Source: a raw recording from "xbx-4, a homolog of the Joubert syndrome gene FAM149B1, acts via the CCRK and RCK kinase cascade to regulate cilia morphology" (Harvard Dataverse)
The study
XBX-4 is the worm homolog of the Joubert syndrome protein FAM149B1. The authors filmed GFP-tagged XBX-4 in sensory cilia of live wild-type worms and dyf-18 mutants (DYF-18 is the worm CCRK kinase), in AWA, amphid and phasmid neurons, for kymographs and particle velocities. All recordings were deposited, including those filed as not moving or discarded.

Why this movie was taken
It is one of several wild-type AWA recordings, with dyf-18 recordings for comparison. It shows a live head, imaged at the cilia of the AWA olfactory neuron. Grey is XBX-4::GFP (488 nm), expressed from a gpa-4-derived AWA promoter (inferred from the file name); dendrites and autofluorescence may also appear. Single plane, one channel, 141 frames 0.301 s apart, 0 to 42.1 s; 512 x 512 px at 0.133 µm per pixel (about 68 µm across). No stimulus is recorded; age, immobilisation and orientation are unknown. Frames are lightly smoothed, with fixed contrast (gamma 0.66) and no bleach correction; bright spots may clip. The stack appears motion-aligned, so shifting black edges and whole-image jumps or rotations can be artefacts.

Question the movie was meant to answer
Where is XBX-4::GFP in wild-type AWA cilia, and does any of it move along them, in which direction and how fast?

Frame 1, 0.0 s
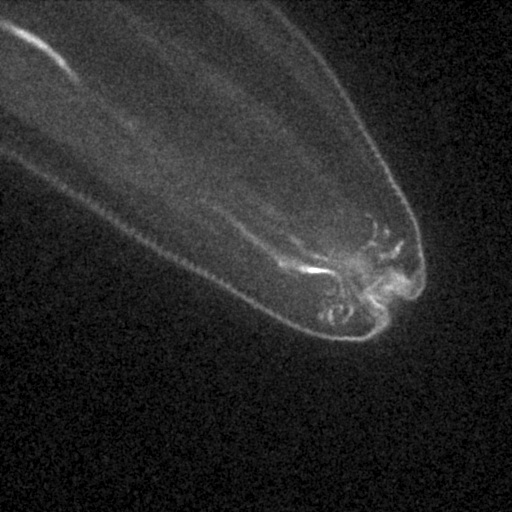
This is the head of a live worm, where the AWA olfactory neuron sends a dendrite to the nose and ends in a branched cilium whose tips are embedded in sheath glia. From other work, intraflagellar transport (IFT) builds such cilia: kinesins carry cargo along microtubules toward the tips, and dynein-2 brings it back. In AWA, the IFT protein OSM-6 is seen moving along the primary stalk and only very rarely in the thin branches (PMC11593760). XBX-4 acts with DYF-18, a CCRK kinase that shapes AWA cilia through the kinase DYF-5 (PMC9391949). The recording asks whether XBX-4 travels along the cilium or stays in place.

XBX-4::GFP is already unevenly distributed. A dim dendrite runs forward to a slight swelling, probably the ciliary base. The protein is most concentrated in a stretch about 4 µm long that begins nearly 3 µm beyond the swelling, probably within the cilium's stalk. Fainter filaments continue toward the mouth, and curled threads beside it are probably terminal branches, so some XBX-4 appears to reach the distal cilium. Similar threads across the mouth may belong to the other AWA. The bright process farther back is probably a dendrite crossing the focal plane; the body outline and mouth glow are likely cuticle autofluorescence. One frame shows this distribution but cannot reveal transport.

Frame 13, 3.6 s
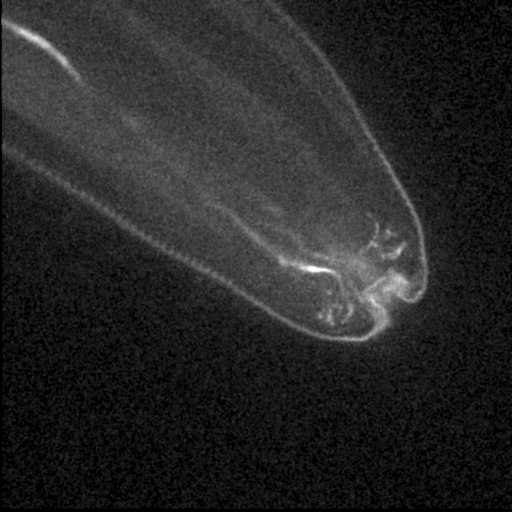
The AWA cilium keeps its main XBX-4 store in place for these 3.6 s. The protein stays concentrated along the same stretch beyond the presumed ciliary base, with no sign of the patch spreading toward the tips or draining back into the dendrite. In other C. elegans cilia, IFT trains travel at roughly 0.5-1.2 µm/s, so one could cross much or all of this 4 µm stretch in that time. The steady patch therefore suggests a retained pool, or one where arrivals balance departures. Individual trains could be hidden within it, and I cannot follow a discrete particle along the stalk.

The terminal branches also hold still. The curls near the mouth look like a loop in one frame and like arcs and dots in another, but the arcs keep their places from second to second, and the curls and lips settle by only about 0.2-0.3 µm relative to the stalk. The varying outlines are mostly the graininess of a dim signal rather than XBX-4 redistributing, branches remodelling or the head moving.

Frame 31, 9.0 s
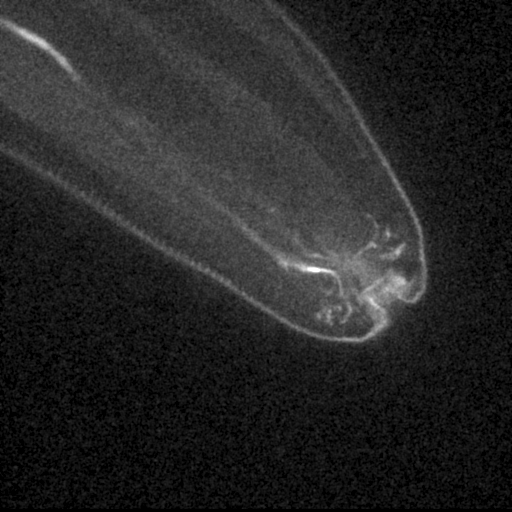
The AWA cilium still keeps most of its XBX-4 in the stalk. Over another 5.4 s the dense stretch neither lengthens nor shifts toward the dendrite or tips, which strengthens the case for a retained or continually replenished pool, although clipping could hide modest exchange within its core.

Just beyond this store, the thread that bends toward the mouth is present throughout but brightens briefly, for two or three frames near 6.5 s and most strongly in a single frame at 9.0 s, easing by 9.3 s. A moving IFT train should appear as a spot that advances along the thread, whereas at 9.0 s a stretch of about 3 µm brightens together within 0.3 s, several times faster than IFT could fill it. XBX-4 is therefore probably already lying along the thread, which may have crossed the focal plane more exactly for an instant.

The curls, the branches across the mouth and the lips stay within about 0.1 µm of their places, so neither remodelling nor a lasting head movement is seen. XBX-4 reaches the branches, but its route and speed remain unresolved.

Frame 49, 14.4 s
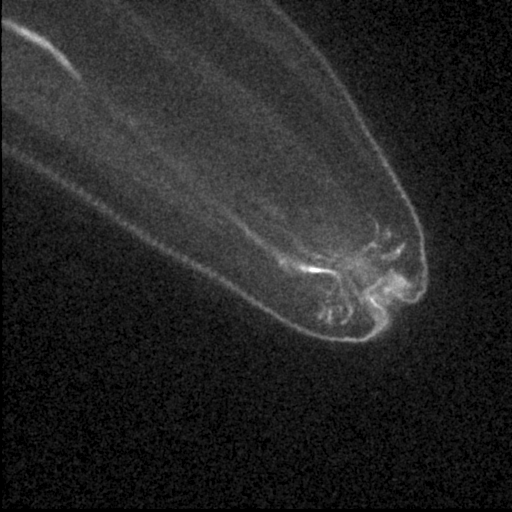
The AWA cilium still holds its dense XBX-4 pool in the stalk, with no net shift toward base or tips after 14.4 s. Exchange within the pool remains possible, but I cannot follow a train leaving or entering it. Its signal is about a tenth lower than at the start, and cuticle autofluorescence has fallen nearly as much, so bleaching explains this better than protein leaving.

Fine threads run beyond the bend: the main one heads into the nearest curl beside the mouth, and a fainter one turns back as a small hook. This supports reading the curls as this cilium's own terminal branches and means XBX-4 extends into them. The main thread shows no lasting rise in strength and no advancing spot, so its clarity in some frames is not evidence of new branching or arriving protein.

Farther back, a faint line links the bright process with the dendrite leading to the cilium, so they are probably one AWA dendrite dipping out of focus. A weak patch along this path stays in place for 5.4 s, although a motor moving at typical IFT speeds would carry cargo about 3-6 µm. It is therefore not evidence of transport, and may be only out-of-focus signal.

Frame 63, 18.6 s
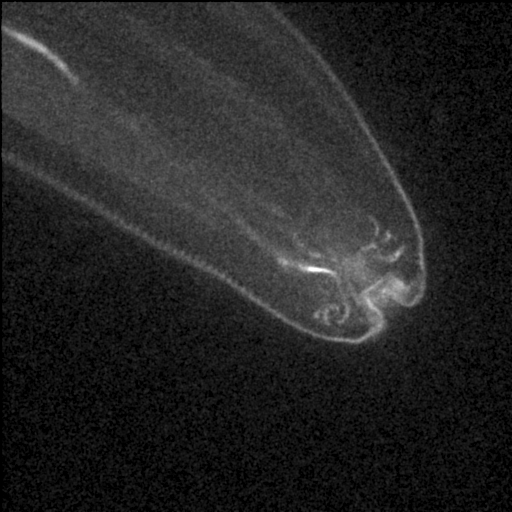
The nose begins to bend, while the AWA cilium keeps its XBX-4 concentrated in the stalk. From about 17 s the lips swing toward the side of the near curls, reaching about 0.5 µm relative to the stalk by 18.6 s; those curls are pulled back by nearly 0.4 µm and the branches across the mouth move forward by 0.3 µm. The rear dendrite also shifts by about 0.7 µm. Opposite movements on the two sides fit a small bend of the head, probably from muscle contraction, and the branches are carried along without remodelling.

The dendrite behind the ciliary base and the basal part of the stalk dim together as the head bends, so they have probably tilted out of focus; the outer stalk does not dim with them. Over 18.6 s, typical IFT trains could have crossed the dense stretch several times, so a stable overall pool is well supported, but it could still hide balanced traffic.

The weak patch along the dendrite shifts only slightly, by about 0.2 µm, after nearly 10 s, so it is not moving cargo. I see no spot I can follow toward the tips or base, so direction and speed remain unmeasured.

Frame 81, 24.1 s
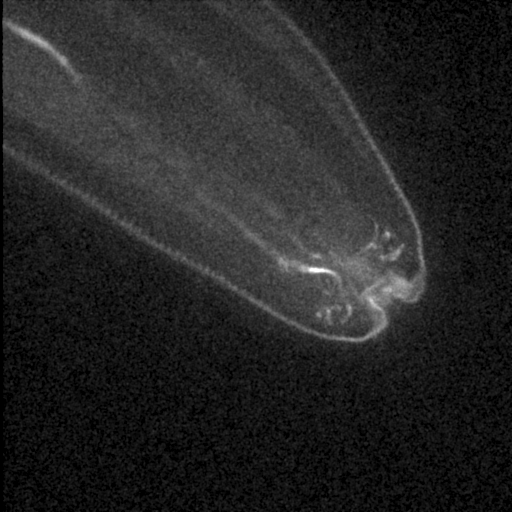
The head completes a small bend and relaxes, while the AWA cilium keeps its XBX-4 pool in the stalk. The lips reach their farthest point toward the near curls at about 19.6 s, roughly 0.6 µm from their resting place, and are nearly back by 23 s; the curls, displaced by about 0.4 µm, and the branches across the mouth largely return with them. The rear dendrite keeps its roughly 0.7 µm shift until about 21.5 s before returning, so different parts of the head relax at different times. Such reversible movement within seconds probably reflects muscle activity rather than branch growth or retraction.

Just beyond the bend, the main thread can be traced almost to the outermost curl at about 22 s, supporting a continuous path from stalk to terminal branches. At 24.1 s its outer part is fainter in the single frame, but that difference is within the grain of so dim a thread and no spot moves back along it, so it is not evidence of XBX-4 returning toward the base.

The dense stretch still ends at the same bend, with no net drift toward base or tips. Whether protein exchanges within it remains unresolved.

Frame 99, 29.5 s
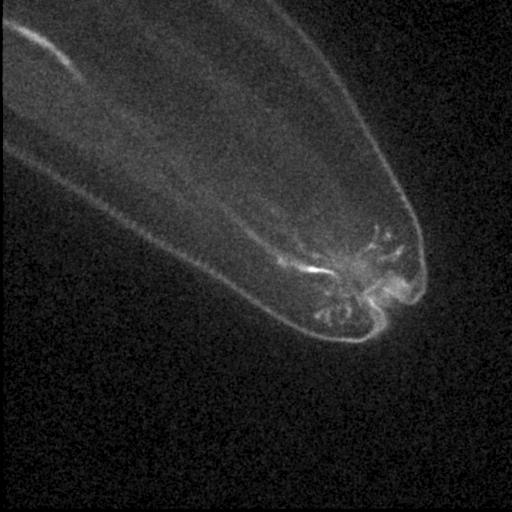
The AWA cilium again keeps its XBX-4 pool in the stalk, with no net spread toward base or tips. Its signal has fallen by roughly 15-20% since the start, but cuticle autofluorescence has fallen by about 16% and the rear dendrite by more, so bleaching explains the loss better than XBX-4 leaving. The pool is long-lived, or its exits are matched by arrivals; rapid local exchange remains untested.

The main thread beyond the bend stays visible near the stalk, while its outer part, toward the curls, appears weaker from about 27 s. Its faintness at 27.7 s lasts only a frame or so, and no spot advances or retreats along it. The branches across the mouth and the rear dendrite drift by only about 0.2-0.3 µm relative to the stalk, so a slight tilt could dim the outer thread, and directed movement of XBX-4 is not shown.

The branches across the mouth point back toward the hazy area behind it. They probably belong to the other AWA cilium, with its stalk out of focus. Neither they nor the nearer curls show clear remodelling.

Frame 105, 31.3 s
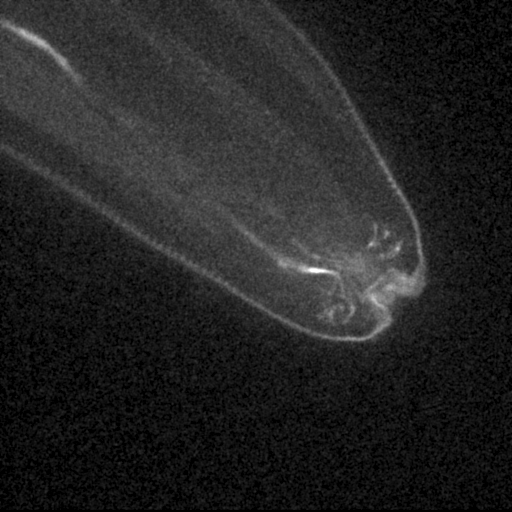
The nose starts a second movement at about 31 s, opposite to the first, while the AWA cilium keeps its XBX-4 in the stalk. Until 30.4 s the lips are nearly at rest; by 31.3 s they have swung about 0.6 µm toward the branches across the mouth. The curls beside the stalk begin to move forward while the branches on the other side move back, as expected when the head bends toward that side. The lips also lose sharpness, so the movement probably has a component through the focal plane. Muscle contraction is the likely cause; the terminal branches are carried with the tissue, with no sign of remodelling.

The main thread beyond the bend remains detectable in every frame. Its stronger and weaker moments within 0.3 s are no larger than the graininess of so dim a signal, so they show neither arrival nor loss of XBX-4. At 31.3 s it can be traced toward the outer curl, supporting its continuity with the terminal branches.

The dense stretch does not move toward base or tips. I still cannot follow a train, so transport speed and direction remain unmeasured.

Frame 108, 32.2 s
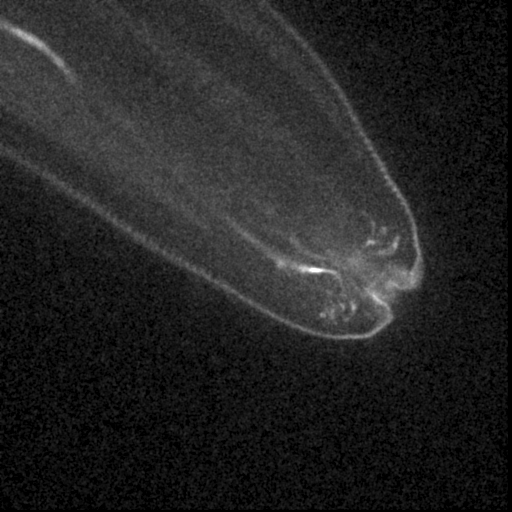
The nose keeps bending toward the branches across the mouth, and the AWA cilium's distal parts are carried with it while the dense XBX-4 pool stays in the stalk. In 0.9 s the lips move from about 0.45 to 0.9 µm from their resting place. The curls beside the stalk are displaced forward, to nearly 0.6 µm, while the branches on the other side move back by about 0.7 µm. The stalk and its base move little relative to one another, so the bend is concentrated in front of them, at the nose. A muscle-driven bend is probable; a stimulus or a purpose cannot be read from this recording.

The main thread shifts sideways with the curls and remains detectable, although faint at 31.6 s. That change is within the graininess of the signal, so there is no evidence that XBX-4 empties from it. The curls and the branches across the mouth change outline as they move, and branch remodelling is unlikely to be this fast. No individual train can be followed.

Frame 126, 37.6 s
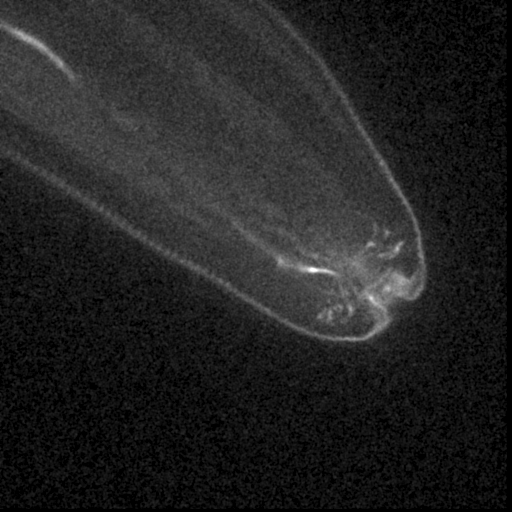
The nose reaches the end of its bend and returns, while the AWA cilium keeps its XBX-4 pool in the stalk. The lips are farthest out, about 1.1 µm, near 33.4 s, stay there until about 35 s and are within 0.3 µm of rest by 37.6 s. The curls follow, out to about 0.7 µm and almost back, so the terminal branches bend with the nose and spring back without remodelling. The rear dendrite stays about 0.5 µm displaced, so the head does not fully regain its earlier posture.

The main thread beyond the bend is traceable toward the near curls at about 34.9 s, displaced sideways by about 0.4 µm, and moves back with the tissue. At 36.7-37.6 s at least two fine, roughly parallel threads can be made out between the stalk's end and the mouth region. This fits the known AWA pattern of a stalk that splits into branches, and suggests XBX-4 lies along more than one; no branch is seen to grow.

The stalk signal is now about 22-25% below its starting level. Cuticle autofluorescence has lost about 18% and the rear dendrite about a third, so bleaching probably accounts for most of it. No spot leaves the stalk, so transport remains unmeasured.

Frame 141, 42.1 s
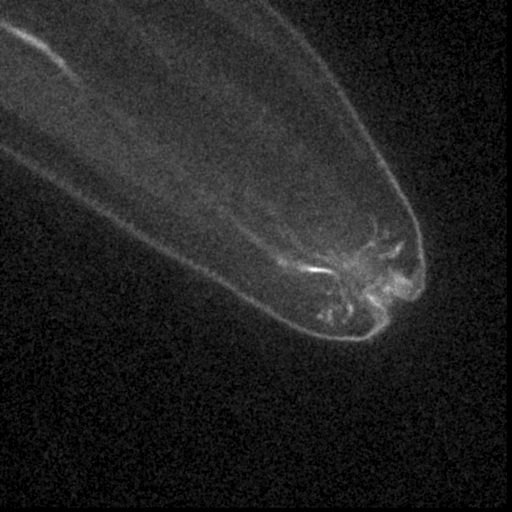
The AWA cilium ends the recording with its XBX-4 pool still in the stalk, but dimmer. Since the start the outer stalk has lost about 23% of its signal and the core and basal part about 30%, against about 20% for cuticle autofluorescence and 40% for the rear dendrite. Bleaching probably explains most of this; the basal part also softens slightly, which tilt or a small outward shift of XBX-4 could produce. True protein loss cannot be separated from bleaching here.

After the bend, the lips and curls come to rest within about 0.2 µm of their earlier places. The main thread stays visible, and its outer part strengthens over about 4 s until the path into the near curl is continuous at 41-42 s. Arriving XBX-4 could do that, but no spot advances along it, and settling back into focus is likelier. The branches across the mouth show no clear remodelling.

Over 42 s, XBX-4 is concentrated in the stalk and extends into terminal branches, probably retained or in balanced exchange. Traced along dendrite, stalk and main thread, the signal gives no slanted tracks in either direction. Regular trains adding about a tenth to the local signal would have shown; weaker or rarer ones, and traffic inside the clipped core, could be missed.

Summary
AWA detects odours with a cilium whose stalk splits into fine branches near the nose. In worm cilia, kinesins carry IFT cargo toward the tips and dynein-2 returns it; in AWA such traffic has been seen mainly in the stalk (PMC11593760). XBX-4, which acts with the kinase DYF-18 (PMC9391949), could travel this way or be held in place.

Here, XBX-4::GFP forms a dense stretch of about 4 µm in the presumed stalk from 0 to 42.1 s, with no net spread toward base or tips. It is probably a retained pool, or one in balanced exchange. Its signal falls by about 23-30%, while cuticle autofluorescence falls by about 20% and the rear dendrite by 40%, so bleaching is the likeliest main cause. Weaker XBX-4 reaches the dendrite and curled terminal branches; those across the mouth probably belong to the other AWA.

The nose bends twice: toward the near curls at about 17-23 s (lips about 0.6 µm, peak 19.6 s), then the opposite way from 31 to 37 s (about 1.1 µm, peak 33.4 s). The branches are carried along and return, without clear remodelling. The thin connecting thread is present throughout; most of its frame-to-frame changes are graininess, apart from a brief brightening at 9.0 s and slower changes in its outer part.

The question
The movie answers the question partly. Location is fairly clear: XBX-4 is concentrated in the presumed AWA stalk and extends into the terminal branches and dendrite. The frames at 0.0, 14.4, 24.1, 32.2 and 42.1 s all show the stalk pool; 14.4 and 42.1 s show its connection to the near branches well.

Directed movement is not detected. Along dendrite, stalk and main thread there is no slanted track toward tips or base, so I give no direction or speed. Regular trains adding about a tenth to the local signal, at 0.5-1.1 µm/s, would have been visible. Weaker or rarer trains, and traffic inside the clipped core of the stalk, are not excluded. This wild-type recording alone cannot test DYF-18's effect.

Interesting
1. The dense XBX-4 stretch begins nearly 3 µm beyond the swelling taken as the ciliary base and peaks more than 4 µm beyond it. A local anchor or different microtubule organisation could hold it there. The offset is clear; its cause is uncertain, because stalk tilt or thickness could mimic it. Co-label the transition zone and IFT proteins, and take z-stacks.

2. The dense pool keeps its place for 42 s while dimming roughly in step with the rest of the head. It could be stably bound or continually replenished, and bleaching and clipping hide small losses. Bleach half the stalk and measure recovery in wild type and dyf-18 mutants; with ODR-10, the AWA stalk regains about a third of its signal in 40 s, less without IFT (PMC11593760).

3. The curled branches contain brighter arcs and dots that keep their places over time. XBX-4 might collect there, but my confidence is low: a branch pointing through the focal plane would also look like a dot. Compare XBX-4 with a uniform membrane marker in rapid volumes from well-immobilised worms.

